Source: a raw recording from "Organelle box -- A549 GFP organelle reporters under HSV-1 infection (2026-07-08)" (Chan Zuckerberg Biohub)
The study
Live human A549 lung adenocarcinoma cells, each well carrying one GFP-tagged organelle marker, were left uninfected or given mCherry-tagged herpes simplex virus 1 (HSV-1) at MOI 3 and imaged on a spinning-disk confocal. For this marker there are 32 infected fields (wells B2, C2) and 18 uninfected control fields (A2, D2).

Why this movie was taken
It is one infected field of that collection, not chosen for what it shows. Top left: GFP-tagged TOMM20, marking the mitochondrial outer membrane (maximum projection, which may not span the whole cell depth). Top right: label-free phase, one plane. Bottom left: the virus's mCherry, which fills infected cells, one plane. Bottom right: Hoechst (DNA), one plane. Seven frames, at 0, 3, 6, 9, 12, 15 and 18 h after virus was added; 0.351 µm per pixel. Fluorescence is shown at gamma 0.7 with fixed contrast, and the brightest parts can saturate. Bleaching, drift and focus are uncorrected. Cells can move, divide or detach unseen between frames.

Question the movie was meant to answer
After virus is added, do the mitochondrial marker, cell shape, viral mCherry and nuclear DNA stain change over 18 h, and if so when and in which cells?

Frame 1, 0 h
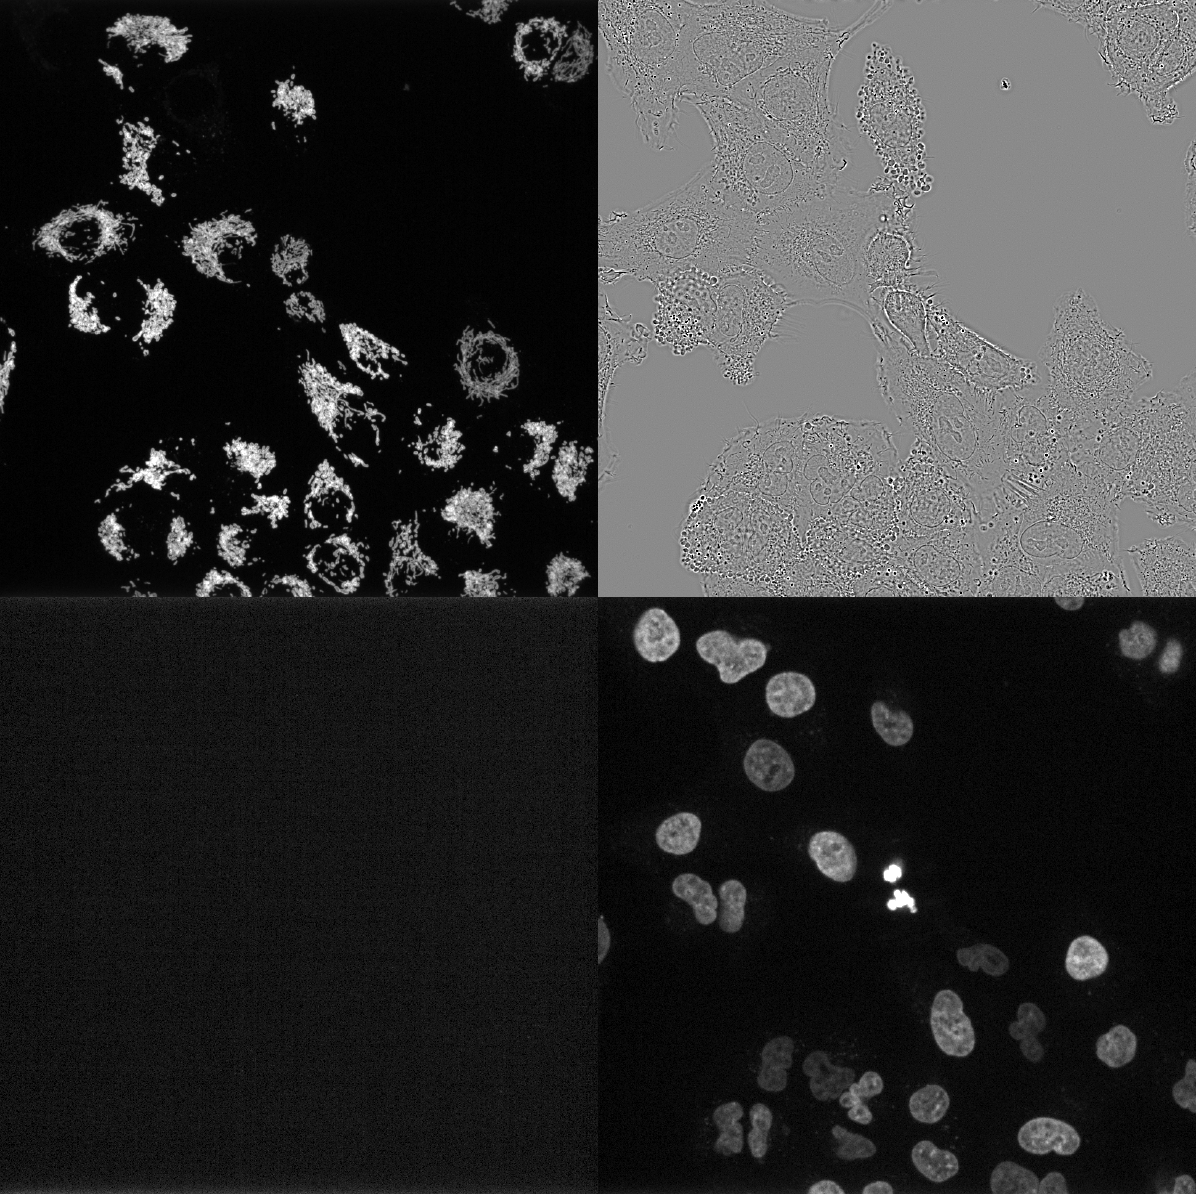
These A549 cells are lung adenocarcinoma epithelium growing in patches, and their mitochondria are outlined by GFP-TOMM20, a receptor of the outer-membrane complex that imports proteins made in the cytosol. Mitochondria normally fuse, divide and travel along microtubules, so their layout reflects both metabolic state and cytoskeletal organisation. HSV-1 capsids use those same microtubules to reach the nucleus, where viral genes are expressed and viral DNA is replicated. At MOI 3, about 95% of cells would be infected if particles were distributed randomly. The experiment asks whether the viral reporter, mitochondria, cell shape and host DNA then change together, and in which cells.

At present no cell shows mCherry above background, as expected before viral protein accumulates, so this is effectively the baseline. Most cells are spread and attached. Their mitochondria sit as short rods and threads in rings or crescents beside the nucleus; one isolated cell has longer filaments encircling it. A few cells carry almost no tag, so brightness already varies between cells. Nuclei are textured, and several are lobed or paired, a variation that precedes any viral effect. Two small adjacent cells hold very compact, bright DNA and have fine fibres at their edges, probably sisters finishing mitosis, although the lumpy DNA leaves apoptosis possible. Vesicle-laden cells are also present before infection could explain them.

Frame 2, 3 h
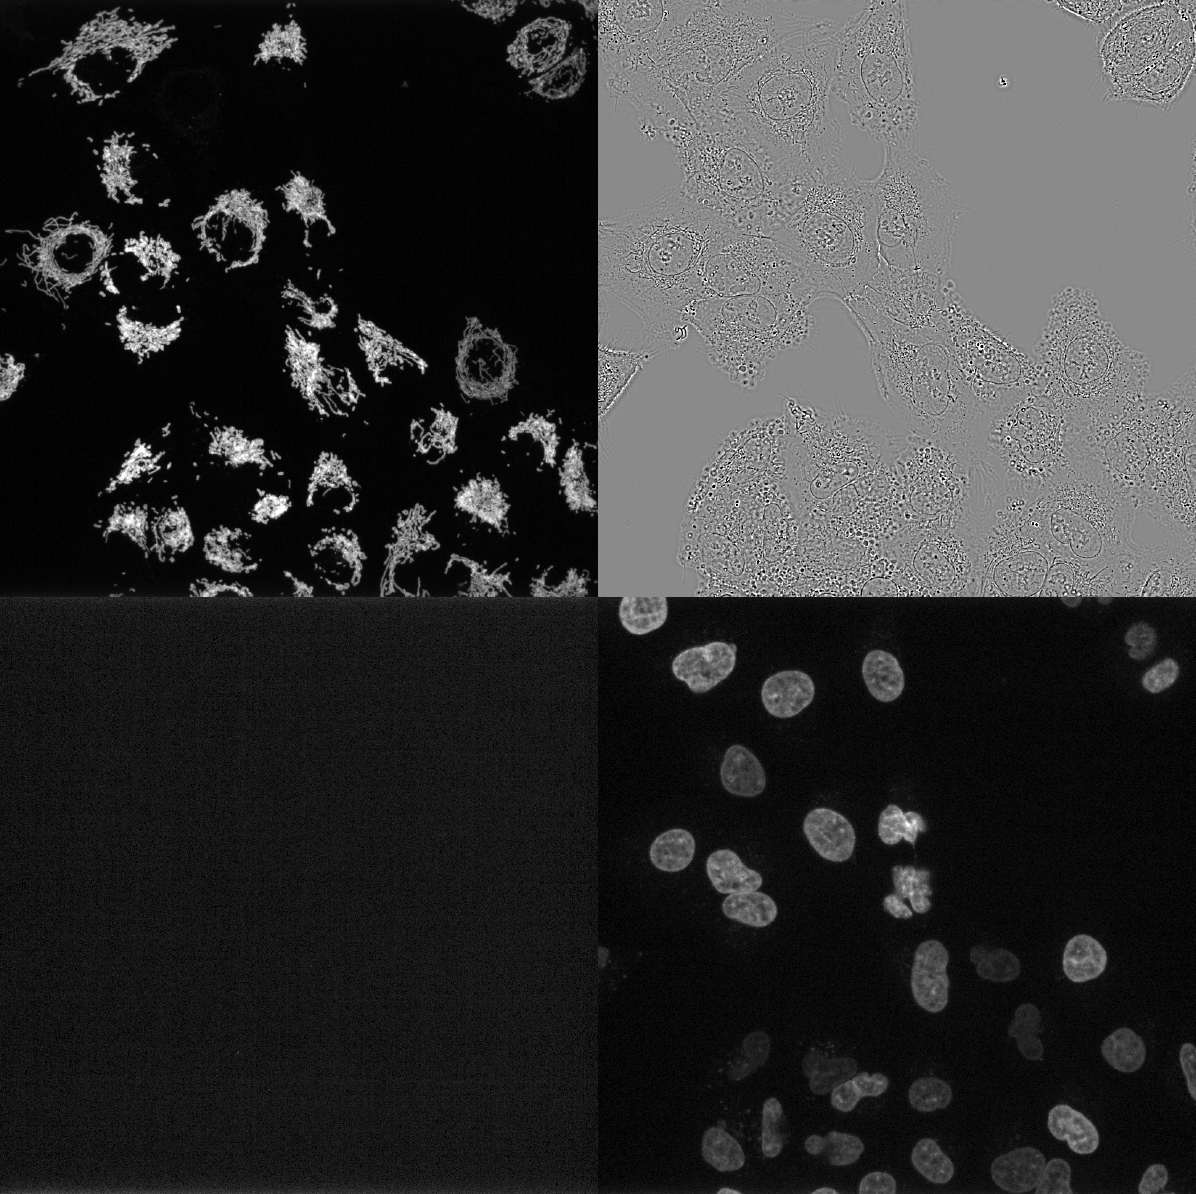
The two small cells with compact DNA have left mitosis. Their chromatin has decondensed into larger, still lobed nuclei, their bodies have spread, and their mitochondria have moved apart with them. A thin strand of DNA runs from the upper daughter nucleus toward the lower one, probably a chromatin bridge left by chromosomes that did not separate cleanly. Imperfect division therefore explains the lumpy DNA at 0 h better than apoptosis.

Elsewhere, mitochondria have lengthened in several cells. Near the left and upper-left edges, short rods have become long threads that curve around the nucleus and reach outward, while many cells in the lower patch keep compact clusters of short elements. Fusion has probably outpaced fission in the responding cells, with microtubules drawing the network out. One of three uninfected fields shows a similarly small gain over the same 3 h, so this cannot yet be credited to virus. The elongated, vesicle-laden cell has also flattened and lost much of its granularity, as in recovery from handling or fresh medium, yet the field as a whole hardly gains covered area while uninfected patches are already spreading into their gaps.

No cell shows mCherry yet. Viral entry and early gene expression may already be under way, but reporter protein has not accumulated detectably. Most interphase nuclei keep their textured chromatin.

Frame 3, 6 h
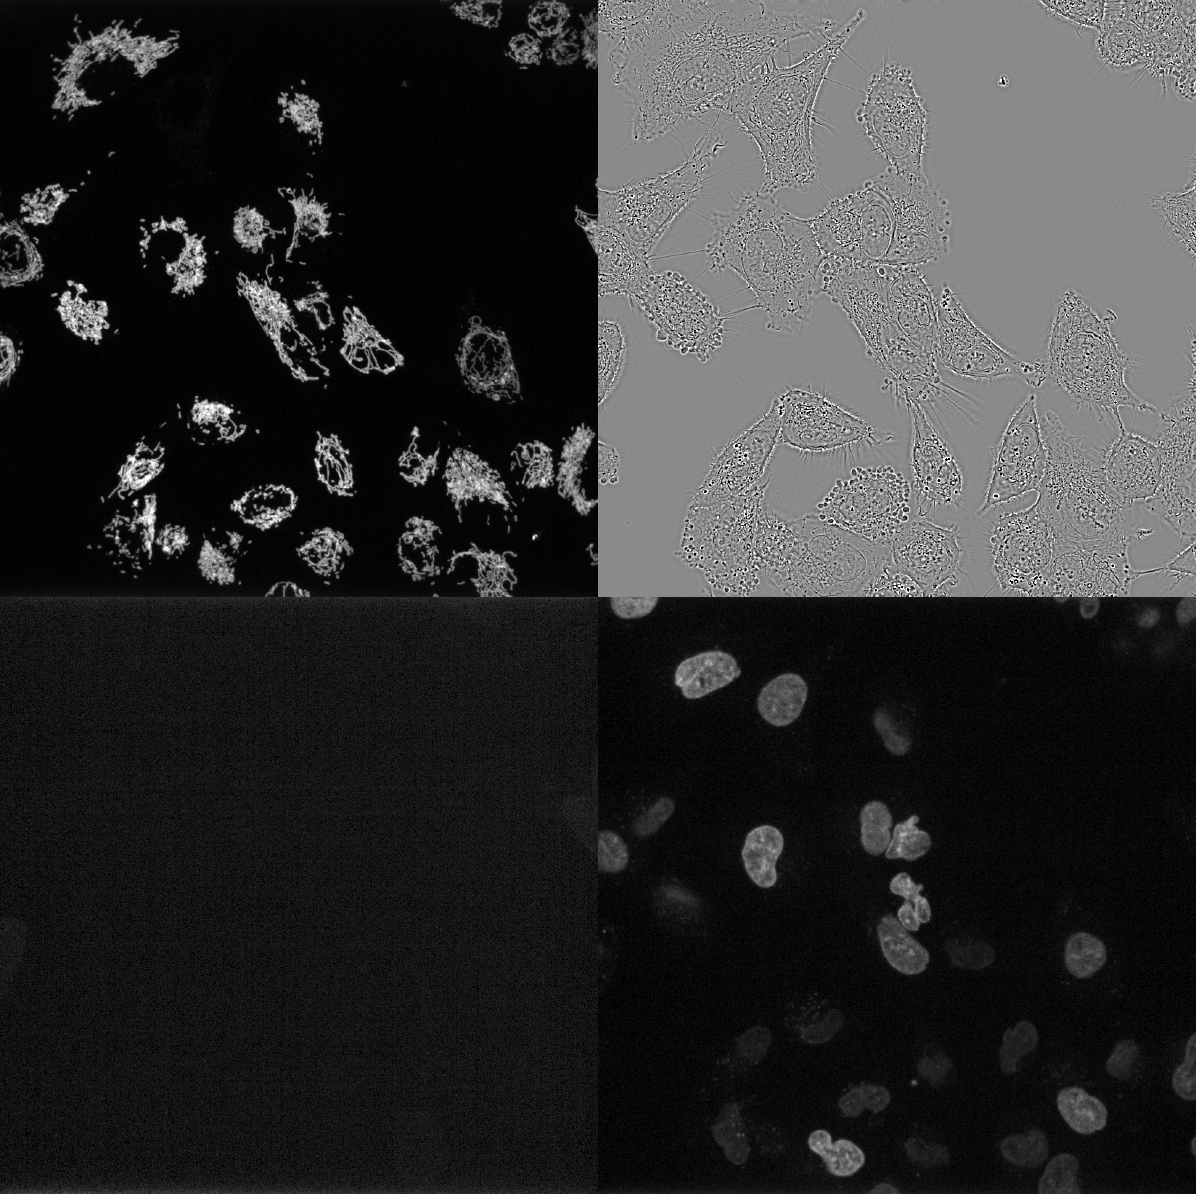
Infection is probably now reaching viral protein expression, and the epithelium is losing its spread, cohesive form. The first mCherry appears just above background in about three cells, at the left and right edges and in the lower patch. Many more cells have narrowed or rounded, opening gaps and leaving retraction fibres where adhesions still hold, and covered area falls from about 62% to 58%. Uninfected patches keep spreading over these hours, so ordinary motility or handling stress is a poor explanation. Most of the narrowing cells lack detectable mCherry, so early viral remodelling of actin and adhesions probably precedes visible reporter.

Mitochondria reorganise with cell shape, but not uniformly. Several compact clusters in the lower patch have opened into rings and threads, and the triangular central cell has long arching strands, while the upper-left cell's network has shortened. A single fusion response therefore no longer fits.

The DNA stain drops by more than half since 3 h, against a fifth or less in uninfected fields, so bleaching alone cannot account for it. Thickening cells lift some nuclei out of the focal plane, and the dim lower-patch nuclei have lost their bright centres, which may be the start of viral nuclear change. Sharper nuclei stay textured. The post-mitotic pair remains lobed, fitting imperfect division.

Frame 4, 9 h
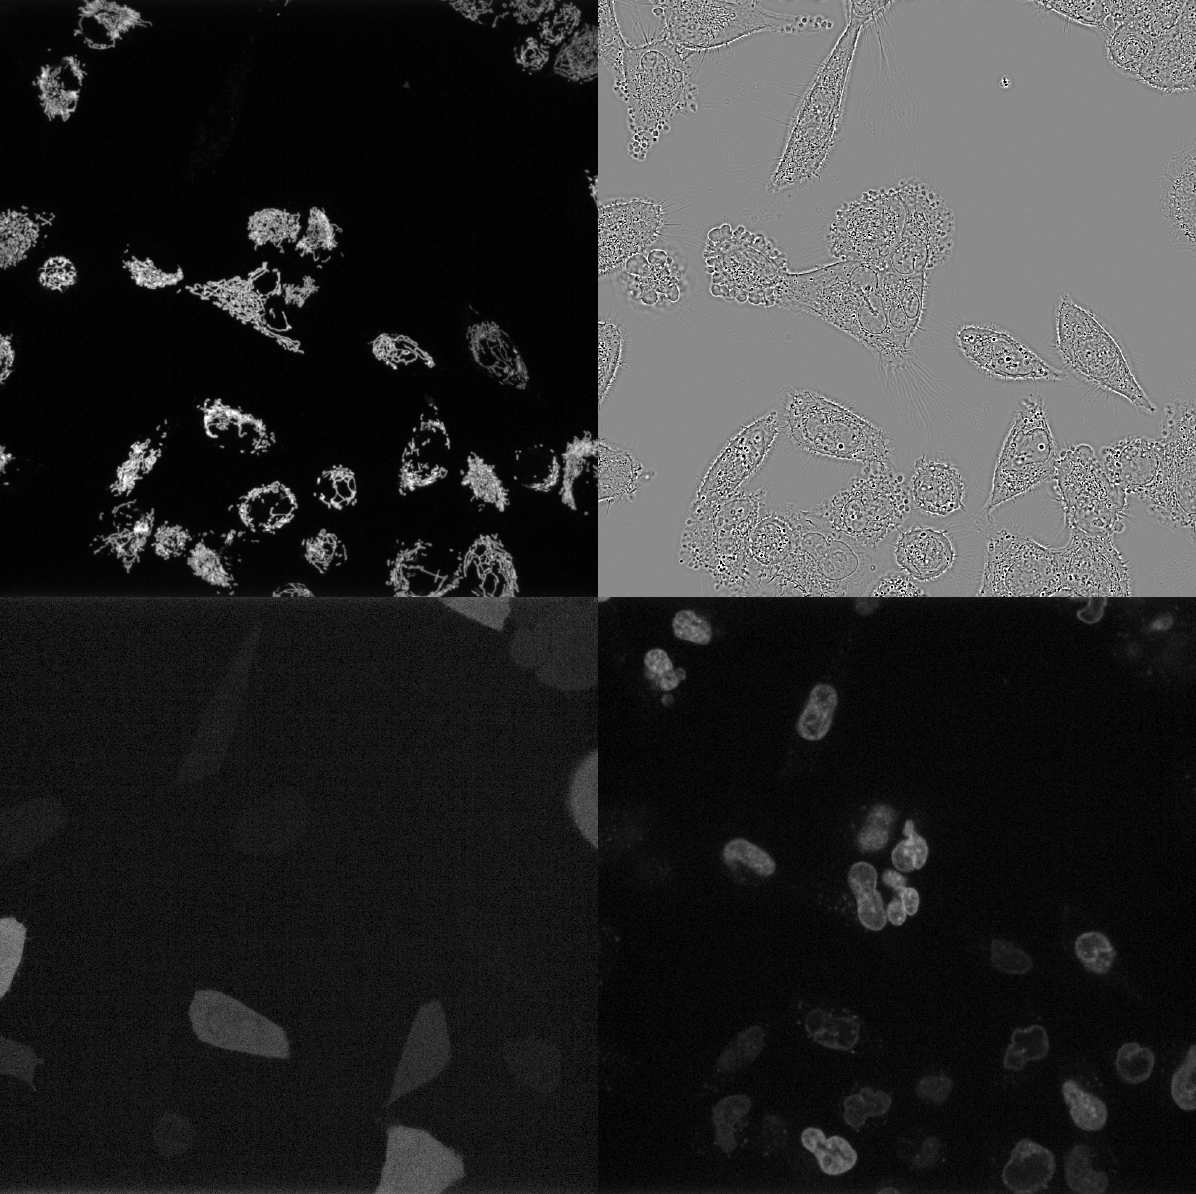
Infection has moved into clear viral protein expression, but cells are out of step. About a dozen now show mCherry, strongly in the oval and triangular lower cells, one at the bottom edge and several at the field margins. Staggered entry, differing genome doses and innate responses could explain the spread; in other cells infected at MOI 5, reporter onset differed by more than 3 h [PMC5671993]. In the upper central pair, faint mCherry fills one cell and stops at the visible border with its neighbour, a daughter of the 0 h division.

Several positive cells also have chromatin drawn into a thin, uneven nuclear rim around a dim interior, an arrangement not seen in uninfected fields at this time. That fits HSV-1 replication compartments expanding and pushing host DNA outward, though viral DNA is not labelled. Two nuclei with DNA weighted to the edge lie in cells without detectable mCherry, so this change can precede the reporter.

Mitochondria in the oval cell bunch along one side, and those in the triangular cell are short and scattered, whereas the mCherry-negative central cell keeps a long, branched network.

Shape does not track the reporter: the brightest cells have smooth outlines, while two heavily blebbed cells to the left show none. Blebbing may reflect stress, early infection or actomyosin contraction. The elongated, once vesicle-laden cell has gone, leaving a faint footprint of adhesion remnants; it detached or crawled away unseen.

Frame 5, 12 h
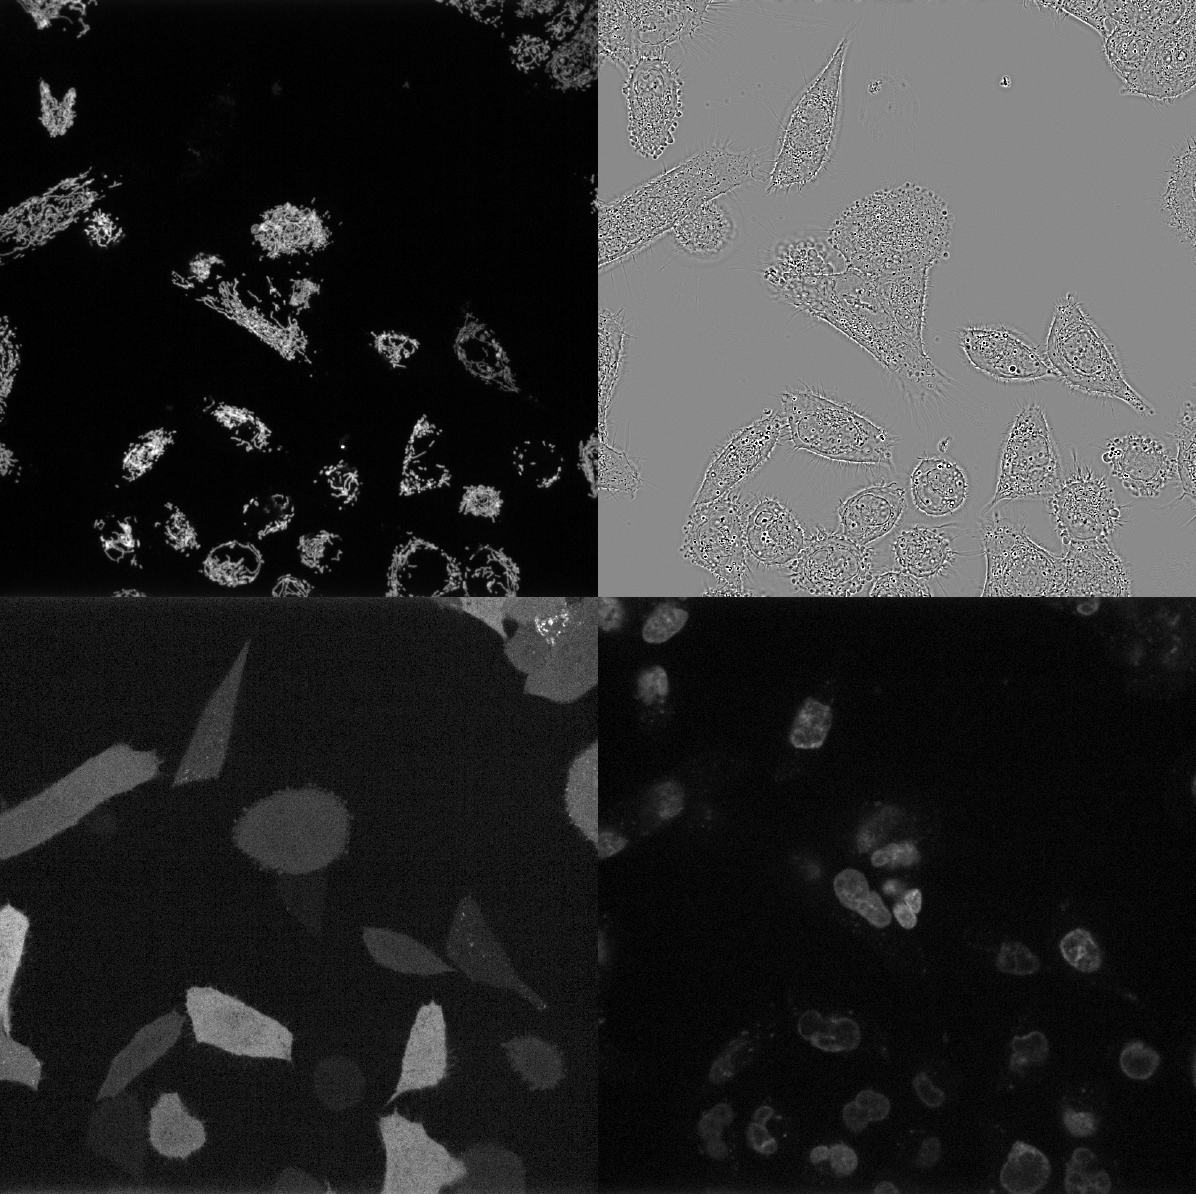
Viral protein expression has spread through most of the epithelium and intensified in the early cells. About twenty cells now carry mCherry, and the oval, triangular and bottom-edge cells are much brighter. The late starters suggest slower or lower-dose primary infections, though spread from neighbours is becoming possible. Bright mCherry puncta cluster in one upper-right cell, with finer ones in the upper triangular and right-hand cells; they could be viral protein aggregates or lysosomal material.

DNA rims persist in the lower-patch nuclei that had them and have appeared in few others, consistent with replication compartments that are maintained rather than suddenly widespread. The mCherry-negative central cell's nucleus remains filled.

Mitochondria are short and peripheral in the triangular cell, and sparse, separate fragments in the round cell at far right. Yet a cell at the left edge whose mCherry has risen strongly from a faint level is elongated with long, parallel mitochondria, so reporter expression does not dictate fragmentation or rounding.

Blebbing has largely subsided around the upper central cells, which spread as mCherry rises, making irreversible apoptosis an unlikely explanation there. The border seen between them at 9 h is no longer clear, their two mitochondrial masses have merged, and mCherry is now level across the joint body. This fits cell fusion mixing their cytoplasm, although overlap or reporter onset in the second cell could mimic it.

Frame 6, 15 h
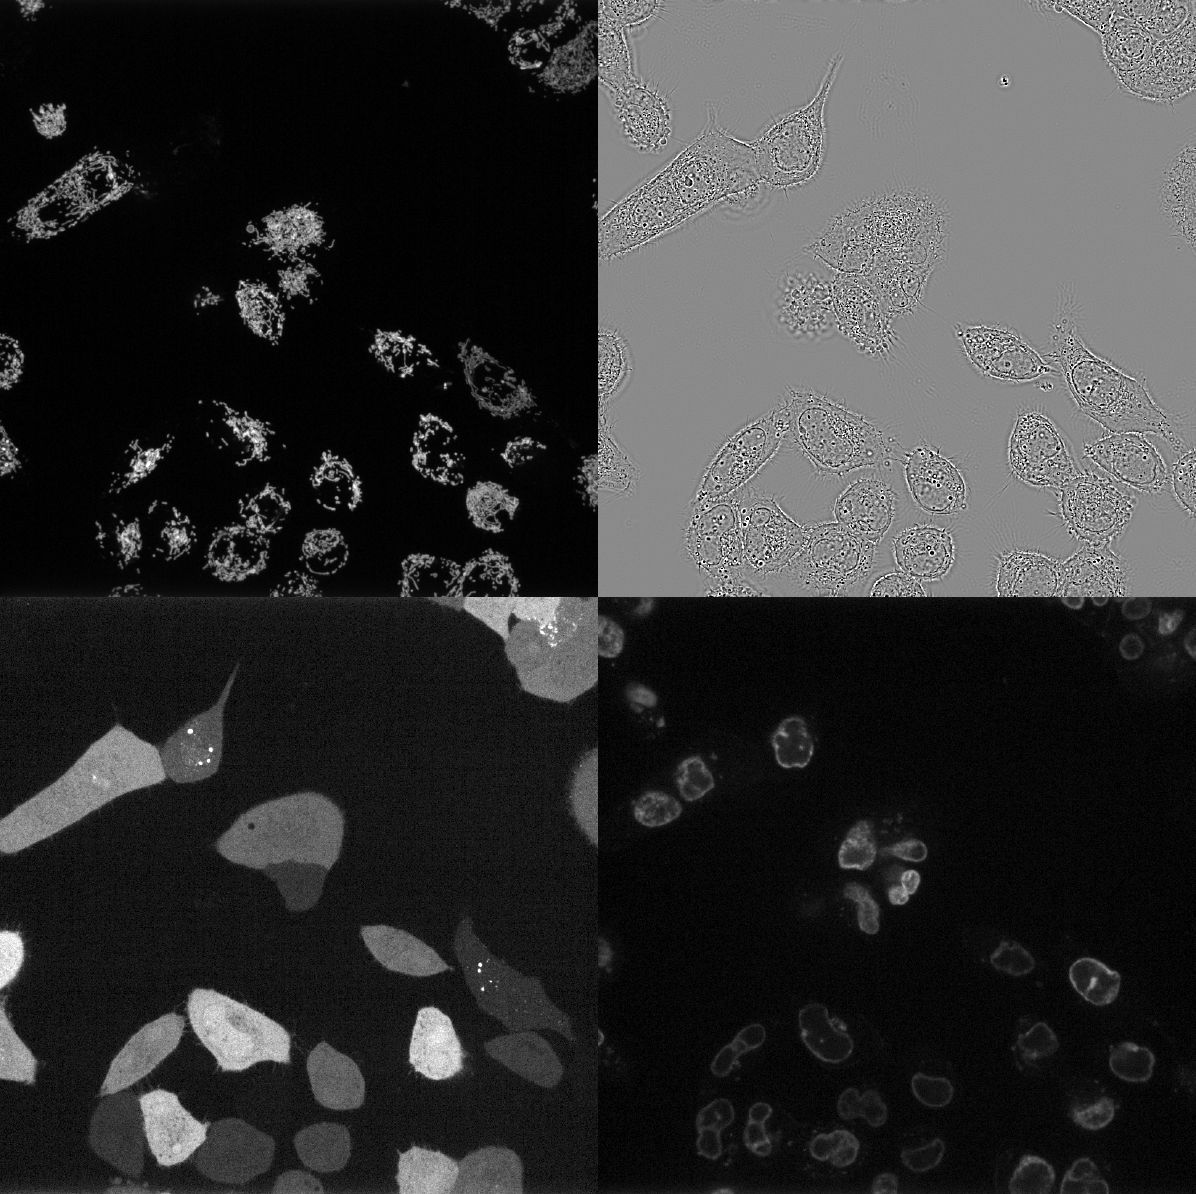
Infected nuclei are now being remodelled across most of the epithelium. In the lower patch and the upper triangular cell, DNA is confined to thin, often indented rims around dim interiors, as expected if viral replication compartments fill the nucleus; about two thirds of measured nuclei are brighter at the rim than at the centre. The elongated left cell lags: it contains two nuclei, both edged with bright DNA but still mottled inside. mCherry has risen in nearly all positive cells, and in the oval cell it is stronger over the nucleus than in an adjacent patch, probably where clustered mitochondria exclude cytosol.

The left cell's long parallel mitochondria have broken into shorter pieces around its nuclei, so its elongated network at 12 h was only an early state. Yet the still mCherry-negative central cell has also retracted and compacted its network beside a blebbing neighbour, so silent infection or stress could do this.

Shape still varies: the upper triangular cell contracts to a body with a tail, while the far-right cell spreads. mCherry puncta have grown larger in the upper triangular and right-hand cells, suggesting aggregation or lysosomal uptake. In the upper central group, mCherry remains level across the joined body and its two nuclei but steps down sharply at the next cell below, the other daughter of the early division. That cell has therefore not fused with them, and the step shows that simple contact does not even out the reporter.

